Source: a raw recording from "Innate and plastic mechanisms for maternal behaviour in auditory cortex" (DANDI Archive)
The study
The authors image calcium in excitatory or inhibitory neurons of the auditory cortex of female mice while playing pure tones, recorded pup distress calls and calls morphed in tempo. Virgin females can learn to retrieve isolated pups while co-housed with a mother and litter. The study asks how much cortical sensitivity to pup calls is innate, and how experience and oxytocin shape it.

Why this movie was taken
It is one of many recordings, made to compare responses before and after co-housing. This C57BL/6 virgin female is pup-naive, at baseline. Inhibitory neurons carry a calcium indicator (type not stated); a cell brightens as calcium rises with firing. The sounds are prototypical calls (the most common interval between syllables; labelled j6a, j6b) and a non-prototypical call (j1a). Sound times are not stored, so brightening cannot be matched to a given call. One grey two-photon panel, in vivo; 230 frames at about 3.9 per second, 0 to 58.62 s, cut from a longer recording (raw frames 908-1141 of 1220). Running mean of 5 frames (1.3 s) blurs fast changes; lightly smoothed, fixed contrast, no correction of motion or bleaching. Fine flickering grain is photon noise. Scale not recorded; the view may be rotated or mirrored.

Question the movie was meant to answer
Do inhibitory neurons in a pup-naive female's auditory cortex change their calcium signal while prototypical and non-prototypical calls are played, and which cells, when and by how much?

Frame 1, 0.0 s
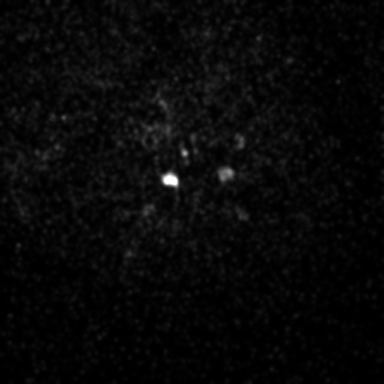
The inhibitory neurons of this pup-naive female's auditory cortex release GABA onto pyramidal cells and one another, and so shape when and how strongly the circuit answers a sound. Thalamic and local excitatory input makes them fire; spikes open voltage-gated calcium channels, calcium enters, and the indicator brightens, then dims over roughly a second or more as calcium is pumped out and buffered. The experiment asks whether these cells respond to pup calls before any maternal experience, and whether the common syllable tempo is favoured.

At the start, few cells stand out, as expected of labelling restricted to interneurons, a minority of cortical neurons. One compact soma is bright enough to saturate the display, with a faint process, probably a dendrite, leaving it. A neighbouring soma is moderately bright, a small spot between them may be a process or the edge of an out-of-focus cell, and several dim somata, some ring-like as when indicator is excluded from the nucleus, lie around them in faint neuropil.

A single frame cannot separate firing from resting brightness: the brightest cell may be active, may express more indicator, or may be calcium-loaded and unhealthy. Its clipped signal could also hide further rises. The dimmer cells have more room to reveal changes.

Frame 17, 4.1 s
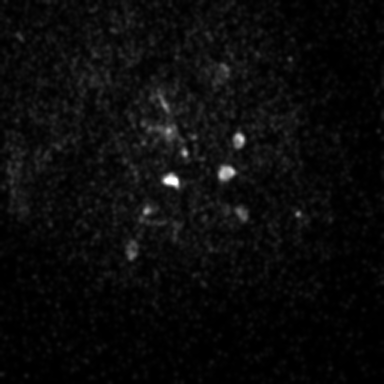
Several inhibitory neurons raise their calcium, in two steps rather than all at once. The dim soma beside the moderately bright cell leads: it brightens from about 1 s and has roughly quadrupled by 2 to 2.5 s, while that neighbour dims by about a quarter. A fainter soma on the same side doubles over the same second, so the lead cell is not quite alone. A second, wider rise follows from about 3 s. The neighbour now brightens strongly, as do two somata on the far side of the saturated cell, and a thin process and the patch beneath it, probably dendrite and soma, stand out by 4.1 s.

The early rise suggests that these two cells have their own drive or a lower threshold. The later group probably shares excitatory input, from a call, a change in arousal or spontaneous activity; the frames cannot say which. A slight focus shift may add to the late step, since the saturated cell also changes outline, but it would not easily explain the first. The small spot changes little, and the saturated cell remains uninformative.

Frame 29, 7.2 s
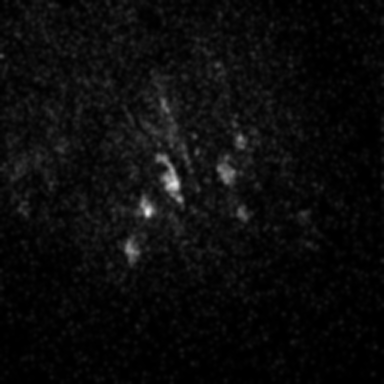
One interneuron on the far side of the saturated cell, the smaller of the two there, probably fires a burst: it more than triples from about 4.6 s, reaches the display limit by about 5.6 s and holds there at 6.7 s, while thin processes, likely dendrites, become visible beside it. Its larger neighbour rises by less, under twofold, so the drive is not equally shared. The moderately bright cell on the other side keeps rising, peaks near the display limit at about 5 s and has lost nearly a third by 6.7 s; the soma that led the early rise fades with it, as expected when firing slows and calcium is cleared. The order of peaks suggests that these interneurons are active in succession. A slow focus drift probably contributes, since the saturated soma enlarges and the small spot fades, although rising calcium could also widen that soma's clipped area.

At 7.2 s the whole tissue moves. The saturated soma smears into a hooked streak and the other somata blur together, too abruptly and too uniformly for calcium clearance, so this dimming is not a fall in firing. The mouse probably moved, spontaneously or startled by a sound; the frames cannot tell which.

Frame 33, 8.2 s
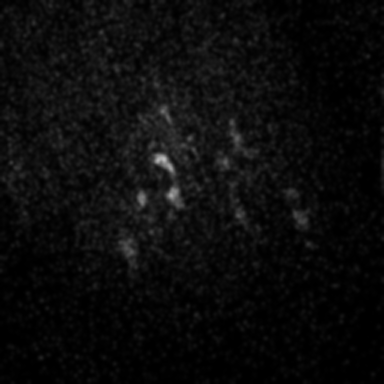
The brain is jerking sideways and probably also shifting in depth, so the brightness changes of these interneurons cannot be read as firing. Nearly all the somata seen at 7.2 s fade together by 8.2 s, one of them almost to background, while faint cell-like patches appear farther out, where almost nothing showed before. Cells leaving while others enter fits an axial shift better than a shared silencing; the smooth one-second fade partly reflects the running mean replacing older frames.

The formerly saturated cell's streak separates into a curved upper part and a compact lower body by 7.7 s, and both persist to 8.2 s. Successive incoming frames place the cell alternately higher and lower along one oblique axis, so the two pieces are most simply one soma caught at different positions and combined by the running mean. Their persistence for about a second is no longer than that averaging lasts, and gives no support for two cells or a dendrite.

Calcium may be falling in the recently active cells as well, but that cannot be separated here. A startle or spontaneous movement remains a guess.

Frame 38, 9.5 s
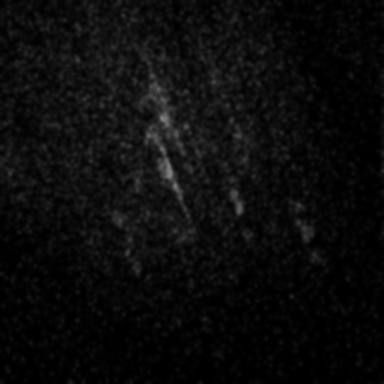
The cortex is still moving, so the interneurons' calcium still cannot be read. The two bright bodies give way to one long, thin streak with a swollen middle, and the interneurons to either side stretch or double along the same oblique axis. Separate cells would hardly all extend parallel processes within a second, and the streak arrives abruptly, as one badly distorted frame would, so brain movement during scanning explains it better than a dendrite filling with calcium.

The upper body is largely lost by 9.0 s and the lower one by 9.5 s, while a new body forms between them from 9.2 s. This fits one soma caught at several positions, and the faint outlying patches may be copies too.

The dimming probably reflects this spreading, perhaps with a depth shift, rather than shared silencing. Displacement for about two seconds suggests more than a brief twitch, perhaps a bout of grooming or locomotion, though that is a guess.

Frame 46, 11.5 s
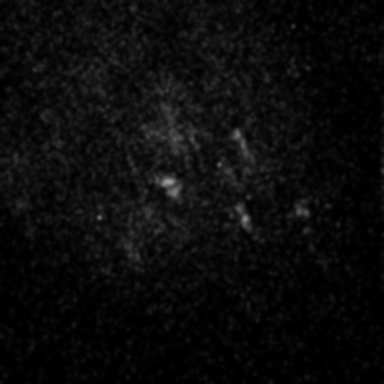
The brain seems to move in repeated jerks rather than one sustained shift, so these interneurons' calcium still cannot be read. The central cell's long streak shortens by 9.7 s, a new streak appears by 10.2 s, and a compact soma builds within it from 10.8 s; by 11.5 s the streak is gone. Its abrupt loss after just over a second fits one badly distorted frame leaving the running mean, and weakens a calcium-filled dendrite as the explanation.

The central soma is becoming sharper but stays far below its earlier saturated brightness, while the diffuse body beside it fades. The imaged plane is therefore probably still off in depth, though lower calcium is not excluded.

To one side, an elongated body barely visible at 10.8 s is clear by 11.3 s. It may be a firing interneuron, but its slant parallels its neighbour's, so a cell carried into the plane is likelier. The movement, now lasting over four seconds, still fits grooming or locomotion, as a guess.

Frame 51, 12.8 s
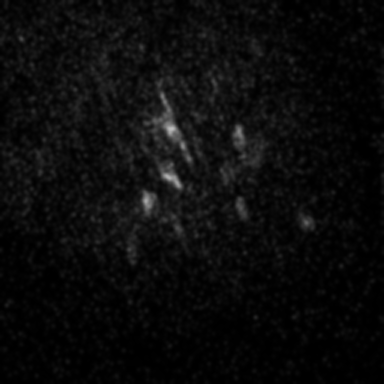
The brain is probably settling into a new position, bringing a different set of interneurons into the imaged plane. Starting at about 11.8 s, a soma beside the central cell appears and strengthens, and a spindle-shaped body grows out of faint haze on the central cell's other side. The outlying cell is replaced by a displaced copy, while the two cells on that side shorten toward compact ovals. Such coordinated changes over about a second fit the running mean filling with frames from a steadier position better than separate bursts of firing, although calcium rises in the two emerging cells are not excluded.

The spindle-shaped cell carries a thin line at each end, sharpening through 12.8 s as its neighbours lose their stretch. The upper line lies where a thin process showed before the movement, so it is plausibly a real dendrite. The lower line ends where the small spot lay, along the earlier smear axis, and is more likely that spot drawn out by movement; a bipolar shape is therefore not established. The central soma now has a dim, ring-like part and a bright edge, probably a different slice through it.

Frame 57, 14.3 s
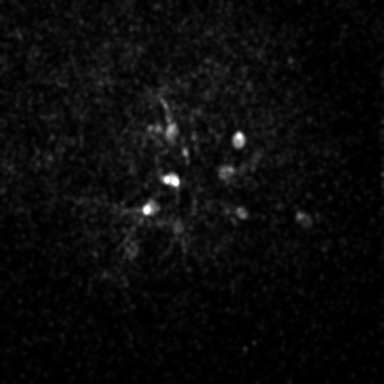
The brain has come to rest, so the interneurons are resolved as separate cells again, and some may also be firing. Between 13.1 and 13.6 s the stretched bodies contract into compact somata, as the distorted frames leave the running mean. Two dim cells become ring-like, as expected if the indicator is kept out of the nucleus, and fine dendrites radiate from the bright cell beside the central one by 13.8 s.

The central soma, that neighbour and the oval cell on the far side brighten steadily to near or at the display limit, each gaining two- to threefold between 12.8 and 14.3 s. By their places, the neighbour and the oval cell are two of those that brightened before the movement. Restored focus concentrates light and must explain part of this, all the more because the dimmer ring-like cell also more than doubles and the soma beyond it gains about two thirds. Calcium rises are plausible but cannot be separated from focus here, and a tilt or depth change is possible because the spindle-shaped cell hardly gains and the outlying one begins to fade after 13.8 s.

The spindle-shaped cell's lower line shrinks to an isolated spot, the same small spot as before the movement, while its upper process persists and curves, as a real dendrite would.

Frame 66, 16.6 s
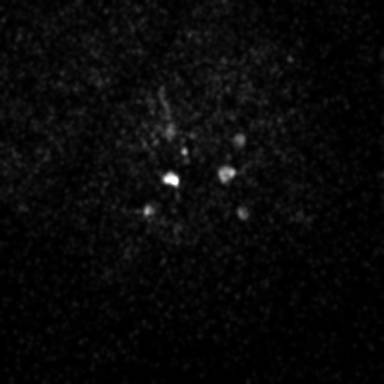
The interneurons now change in opposite directions, probably through both calcium dynamics and a slow drift in depth. The oval cell on the far side dims steadily from 14.8 s, while the bright neighbour of the central soma holds until about 15.4 s and then fades. Staggered declines over one to two seconds fit separate cells ending their firing and clearing calcium. Yet the oval cell also shrinks to a small round profile, and the outlying soma, the spindle-shaped cell and many fine dendrites fade too, so the plane is probably leaving them. The 14.3 s note called the brain at rest; that seems true only sideways.

The ring-like cell beside the oval one brightens clearly from about 15.9 s. Its outline sharpens as it gains, so better focus contributes, but its dark centre stays visible and its smaller companion barely gains, which leaves a calcium rise plausible. The central soma stays saturated and so uninformative. Without sound times, none of this can be assigned to a call.

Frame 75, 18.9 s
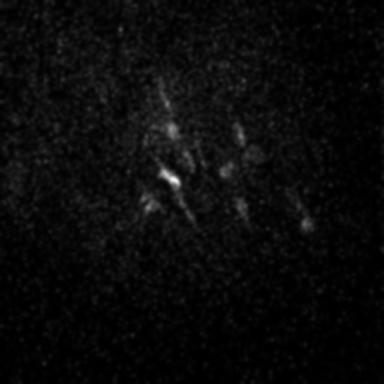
The mouse probably begins a second bout of movement, so the interneurons' calcium again becomes hard to read. The somata lengthen mildly from 17.4 s, and by 18.9 s the central cell is drawn into a long streak along nearly the same oblique axis as in the first bout, a repeat that fits brain displacement better than dendrites filling with calcium.

An outlying soma emerges faintly at 17.4 s and grows clearer, and the spindle-shaped cell strengthens with its upper process. Their return as the others distort suggests a depth shift back toward their plane, supporting drift as the cause of their earlier fading. That process was already visible while the somata were compact, so it is probably a real dendrite.

The ring-like cell stays bright until about 17.9 s, then loses most of its signal by 18.9 s, more than its companion does. Calcium clearance after firing is plausible, but the shift could explain the loss too. The central soma leaves saturation, probably because its light is spread.

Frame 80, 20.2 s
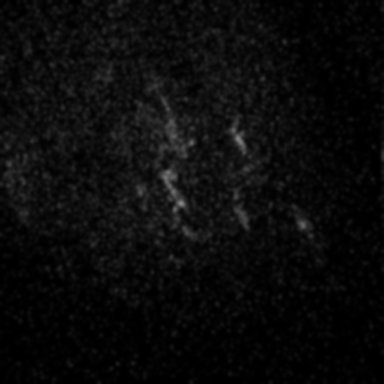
The second bout of movement intensifies, so the interneurons' calcium cannot be read over this interval. The central soma's compact bright body disperses into a long streak by 19.5 to 20.0 s. It then breaks into a broad upper head, a shorter oblique piece and a detached hook below by 20.2 s. Its peak brightness falls throughout, as expected when several displaced positions share the running mean; a depth shift or calcium clearance may add to this.

The central cell's bright neighbour and the rounded far-side cells fade within about half a second, too nearly together to suggest separate endings of firing. One elongated far-side cell instead brightens from about 19.7 s. That could be a calcium rise, but it takes on a kinked outline that the cell below it partly repeats, so overlapping copies or a plane change are likelier.

The spindle-shaped cell's soma is drawn out in line with its upper process, which makes that process less secure as a dendrite than I said at 18.9 s.

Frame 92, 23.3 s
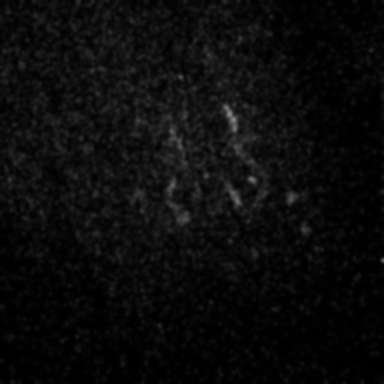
The mouse probably keeps moving, since the brain has not settled after about six seconds of distortion, so the interneurons' calcium stays unreadable. The central cell regains a compact soma by 20.7 s, then gains a long thin streak at 21.2 s that is gone by 22.3 s. A lifetime of about one second again fits a badly distorted frame passing through the running mean. By 23.3 s this cell is only a thin curved piece and a dim round body, probably from displacement, with depth change or falling calcium possibly adding to it.

The elongated far-side cell breaks into faint beads by 21.2 s, so its brightening at 20.2 s did not last. It returns as a bright streak at 22.8 s together with a parallel one below, which favours displaced copies or a plane change over a burst of firing, though a calcium rise is not excluded.

The spindle-shaped cell is drawn into parallel lines at 21.2 to 21.8 s, alongside the central streak, so its upper process can no longer be called a dendrite with confidence.

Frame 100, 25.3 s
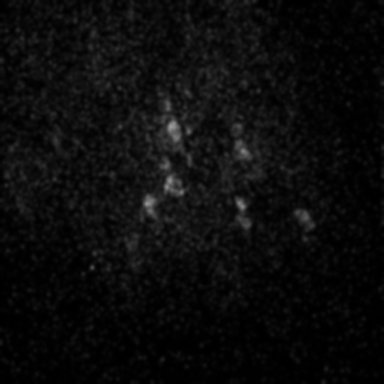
The brain is probably settling after the second bout of movement, so the interneurons are again resolved as separate cells, but in a somewhat different plane. Streaks still dominate until 24.6 s; by 25.1 s they have given way to compact somata on both sides of the field. A thin line reaching the outlying soma lasts only from 23.6 to 24.6 s, so it is more likely motion distortion passing through the running mean than a dendrite.

The central cell, if I have followed it correctly, gathers into a ring-like soma with a bright rim by 25.3 s. Indicator excluded from the nucleus would give this profile, and its loss of saturation fits an off-centre or different-depth slice, though lower calcium could add. Beside it, one soma strengthens and an oval one emerges abruptly between 25.1 and 25.3 s. Firing could contribute, but gains coinciding with the sharpening favour restored alignment and focus.

The parallel far-side streaks at 23.3 s also yield to short, separate bodies, which strengthens the displacement reading over a burst of firing.

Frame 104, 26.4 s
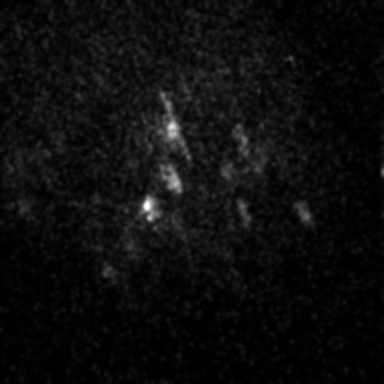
The brain is still shifting, so these interneurons are sampled in a changing plane, and the 25.3 s reading that they were settling was premature. The central cell's ring-like soma merges by 25.9 s with a body beside it, becoming an oblique wedge, while the paired bodies on the far side fuse into one streak and then dim. Faint bodies also emerge between the cells, as expected if the depth changes.

The soma next to the central cell brightens slowly, then jumps to near the display limit between 26.1 and 26.4 s. It lies where the bright neighbour with radiating dendrites lay at 14.3 s, so it is probably that interneuron. A burst of firing could do this. However, such a step within a 1.3 s running mean needs one very bright new frame, and the cell changes shape too, so a move into focus is at least as likely.

The oval cell that emerged at 25.3 s sits where the spindle-shaped cell lay and is probably the same one. It brightens and gains a thin line at each end. The upper one matches its earlier process and may be a dendrite; the lower one again points to the small spot along the smear axis and is probably that spot drawn out.

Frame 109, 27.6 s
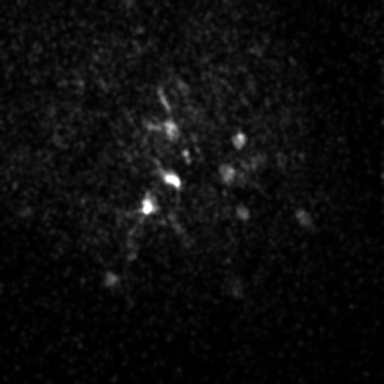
The brain probably comes back to rest after about nine seconds of movement, so the interneurons are resolved as separate cells in nearly the arrangement seen at 14.3 s. The far-side streaks contract into rounded somata by 27.1 to 27.6 s. The wedge-shaped central cell becomes a compact, curved body that brightens from 26.6 s and saturates by about 27.1 s, with a thin process leaving it. Its neighbour reaches its strongest signal of the movie so far and holds it, clipped at the display limit.

Both bright cells also gained on settling the first time, which favours restored focus over firing, though calcium rises could add, particularly in the neighbour. The spindle-shaped cell dims slightly as its neighbours sharpen, so a depth change or falling calcium is plausible there. Its lower line again shrinks to the small spot, but a side branch emerges by 27.1 s across the smear axis and is probably a real dendrite, as are the fine processes below the bright neighbour.

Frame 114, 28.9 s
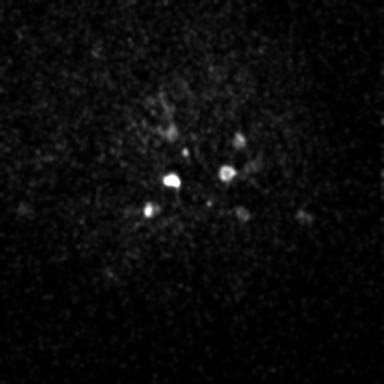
The brain is no longer moving sideways but is probably still relaxing in depth, so the plane slides through these stationary interneurons. The spindle-shaped cell fades with its processes, the outlying soma dims, and the bright neighbour loses its fine dendrites and shrinks to a small core with a dim flank. Dendrites and somata of several cells fading together over about a second fit a plane change better than separate endings of firing, although the neighbour may be clearing calcium as well.

The ring-like cell does the opposite, more than doubling from 27.6 s into a crisp ring around a dark centre, probably the nucleus. Its companion does not gain, so a calcium rise remains possible. The same cell rose, as the same others faded, after the first movement, which suits a plane returning in the same way or an interneuron recruited by movement. But it also rose at 3 to 5 s, before any movement and while the spindle-shaped cell was gaining, so neither movement nor this particular sequence of depths is needed for it to brighten, and I keep the calcium reading open. The central soma's saturated area broadens as its upper process disappears, which suits a different slice.

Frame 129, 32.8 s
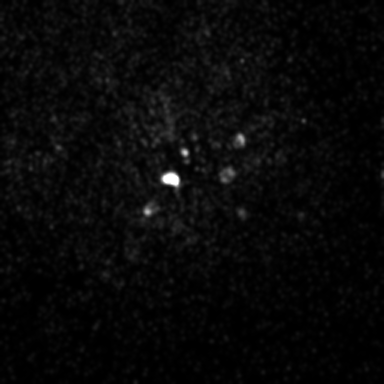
The ring-like interneuron has probably stopped firing and cleared its calcium. It stays bright until about 30.7 s, drops clearly by 31.5 s and is dim by 32.3 s, having lost about 70% of its signal, then holds there. Its position, size and dark centre are nearly unchanged, and the soma beside it keeps its brightness, so a depth change alone explains this poorly. A decline over roughly one to two seconds suits calcium removal, stretched by the running mean. This selective fall strengthens the calcium reading of the rise before it. Whether a call, the end of movement or spontaneous activity drove it remains unknown.

Slow axial drift probably continues as well: the spindle-shaped cell's soma and several dim outlying cells fade, while small beads, perhaps a process, emerge beside the persistent spot. The bright neighbour loses its core mainly by 29.7 s, before the ring-like cell falls, so the two did not decline together. The central soma remains saturated and uninformative.

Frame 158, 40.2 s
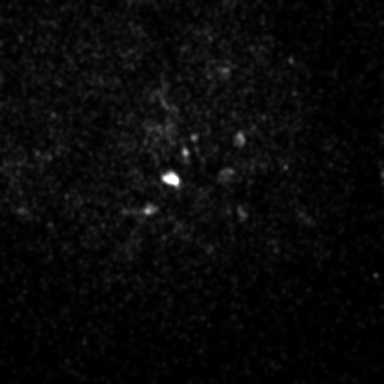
No interneuron shows a strong, isolated calcium rise over most of these seven seconds; slow depth drift, and one brief jolt of the brain near 38.4 s, probably drive most of the change. The ring-like cell keeps dimming, and its ring breaks down to a faint cap by 40.2 s. Continued calcium clearance may contribute, but losing the profile this way suggests that the plane is leaving the cell too. The crooked thread above the central cell lies where the spindle-shaped cell's upper process has been; it varies in sharpness through the interval, as a dendrite crossing a drifting plane would.

Around 38.4 s several somata fade together and the small spot stretches along the axis of the earlier movements, recovering within about a second. So common and brief a dip fits displacement better than shared silencing. The central cell's bright neighbour, already fading, is faintest then and climbs again by 40.2 s with a faint lateral process. Part of that is recovery from the jolt, yet it ends well above its level at 37.5 s, so renewed firing is plausible. A small far-side soma nearly doubles at about 35.3 to 36.3 s and fades while its neighbours do not rise, perhaps a brief calcium transient. The saturated central cell remains uninformative.

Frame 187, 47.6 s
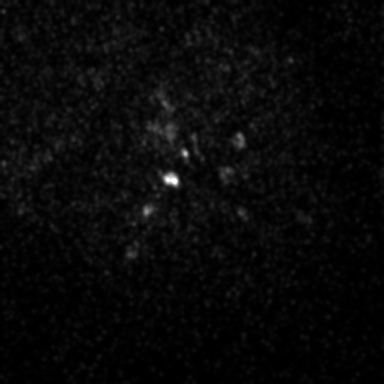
The central cell's bright neighbour probably fires at the start of this interval. Having begun to climb at about 39.5 s, it reaches a peak near 41.0 s, close to the display limit and about twice its level one second earlier, with a lateral and an oblique dendrite visible; it then declines unevenly and is weakest at about 46.5 s. Part of the climb is recovery from the jolt at 38.4 s, but it outgains the somata around it, which favours calcium.

The other interneurons show smaller, unsynchronised fluctuations, probably a mix of weak calcium changes and continuing slow depth drift. The ring-like cell, down to a faint cap at 40.2 s, fills out by 41.5 s, becomes a fuller disc by 44.0 to 45.1 s, then dims. Regaining its profile supports a plane change in its last fade. The soma beside it peaks near 43.4 s and fades to a dim ring, so the two are not in step; small separate calcium rises remain possible.

The central soma partly leaves saturation at 42.5 to 44.0 s, saturates again by 45.1 s, and dims by 47.6 s into two bright lobes. Fluctuating calcium and a shifting slice both fit. A dim body, by its place the larger far-side cell of the opening seconds, re-emerges from about 44.0 s. One bead near the small spot extends into a thin strand by 47.6 s, supporting a process crossing the plane.

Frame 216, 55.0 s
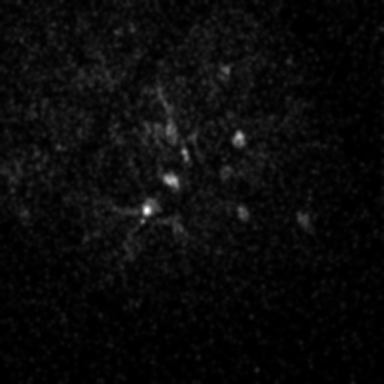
The central cell's bright neighbour probably fires a burst at the end of this interval, the strongest candidate calcium event since the movement ended. It stays faint until 53.8 s, then roughly triples; by 55.0 s its core is at the display limit and thin processes radiate from it in several directions. These do not share one axis and nearby somata stay compact, so they are dendrites rather than motion smear. Spikes that open calcium channels in both soma and dendrites would light them together this fast. By its place this is the interneuron that lit its soma and dendrites at 5 to 7 s, before the first movement, when the central soma was at its broadest; two such events at evidently different slices make calcium a stronger contributor than focus alone.

One far-side soma also brightens by 55.0 s, more than threefold, and the outlying soma returns. That could be shared drive, from a call, arousal or spontaneous activity, but the outlying cell has tracked depth before, so a plane shift may contribute. The depth does drift before the burst: the dim ring-like cell's profile is replaced by a short oblique fragment at about 53 s, and the central soma slowly dims out of saturation. Yet during the burst the small spot, the spindle-shaped cell and the central soma change little, arguing against a large shift at that moment.

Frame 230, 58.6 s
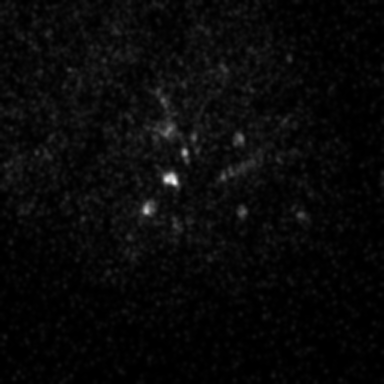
The bright neighbour of the central cell is probably recovering from its burst. Its dendrites peak near 55 to 55.6 s and lose about half their signal by 56.3 s, the lateral one lingering faintly until about 58 s, while its soma core holds near the display limit until about 57 s and is clearly dimmer by 58.1 s. The soma still ends more than twice as bright as before the burst, so clearance is incomplete or some firing continues. In cortical pyramidal neurons, finer compartments lose calcium faster partly because they have more membrane per volume (spines against dendrites; PMC2034355), so this order fits recovery from firing. The far-side soma peaks around 55.5 to 56.0 s and then dims, consistent with partly shared drive.

The depth probably changes at the same time, which weakens the argument from order. As the dendrites fade, the central soma recovers, is saturated from about 56 to 57.5 s, and dims again by 58.4 s; a brief calcium rise there is plausible, but so is a new slice. A beaded oblique band, perhaps a process, emerges beside the dim ring-like cell by 56.5 s and remains after that cell is lost at about 58 s. Other somata remain compact, so smear alone is unlikely.

Some interneurons of this naive female thus plausibly fluctuate, but none can be called call-responsive.

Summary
Cortical inhibitory neurons release GABA, shaping when and how strongly the circuit answers sound. Their spikes admit calcium, which brightens the indicator until it is pumped out and buffered. In this pup-naive female, several interneurons brightened in succession from about 1 to 6.7 s, probably through firing, with slow focus drift contributing: the oval cell first, then the ring-like cell, peaking near 5 s, then the central cell's neighbour with its dendrites. From about 7 to 13 s, and again from about 17.4 to 27 s, the brain was displaced, probably because the mouse moved. Somata became streaks and left the plane, so calcium could not be read. After each bout the neighbour and the oval cell were bright as focus returned, and the ring-like cell rose a little later; after the second bout it stayed bright until about 30.7 s and was dim by 32.3 s. Changes were then smaller, apart from a brief jolt near 38.4 s and a rise of the neighbour peaking near 41 s, until about 54 s, when the neighbour brightened again with its dendrites, peaked near 55.5 s and was dimmer, but not back to its earlier level, by 58.6 s. Slow depth drift probably accompanied much of this, and the central cell was often saturated.

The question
The movie answers this only partly. Individual interneurons plausibly change their calcium during the session in which calls were played, but no change can be tied to a prototypical or non-prototypical call. The best candidates are the oval cell at 1 to 5 s (about fourfold), the ring-like cell at 3 to 7 s (about fourfold) and at 27.6 to 32.3 s (more than twofold up, then about 70% down), and the central cell's neighbour at 4.6 to 6.7 s, near 41 s and at 54 to 58 s (threefold or more in the first and last, clipped at the display limit). Frames within the two movement bouts are unusable for calcium. These sizes are rough, because saturation, smoothing and depth shifts prevent a reliable measure. No preference for call tempo can be inferred.

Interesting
1. The ring-like cell brightened three times: at 3 to 5 s, before any movement, and after both bouts (from about 15.6 and 27.6 s). Movement is therefore not required, although it or its end may still recruit the cell, as motor-related feedback activates some auditory cortical interneurons during locomotion (PMC10216262). A settling plane could mimic the later rises, since axial shifts during running alter brightness (PMC7318612), but the fall at 31 to 32 s was selective. Confidence is low to moderate. Record movement and pupil size with a calcium-independent second fluorophore, and image several depths.

2. The central cell's neighbour lit its soma and dendrites at 5 to 7 s and again at 54 to 56 s, with the central soma at its broadest the first time and dim the second. This may be spiking that invades the dendrites. The dendrites faded before the soma in the last event, as faster clearance in thin processes would predict, but the depth changed at the same moment. Confidence is moderate for calcium, low for the order of clearance. Fast volumetric imaging with simultaneous cell-attached recording would test it.

3. Successive calcium rises preceded the first movement at about 7 s. They could reflect rising arousal, a sound that also startled the mouse, or coincidence. Confidence is low from one event. Align many movement onsets, with and without sound, to motion-corrected calcium traces.

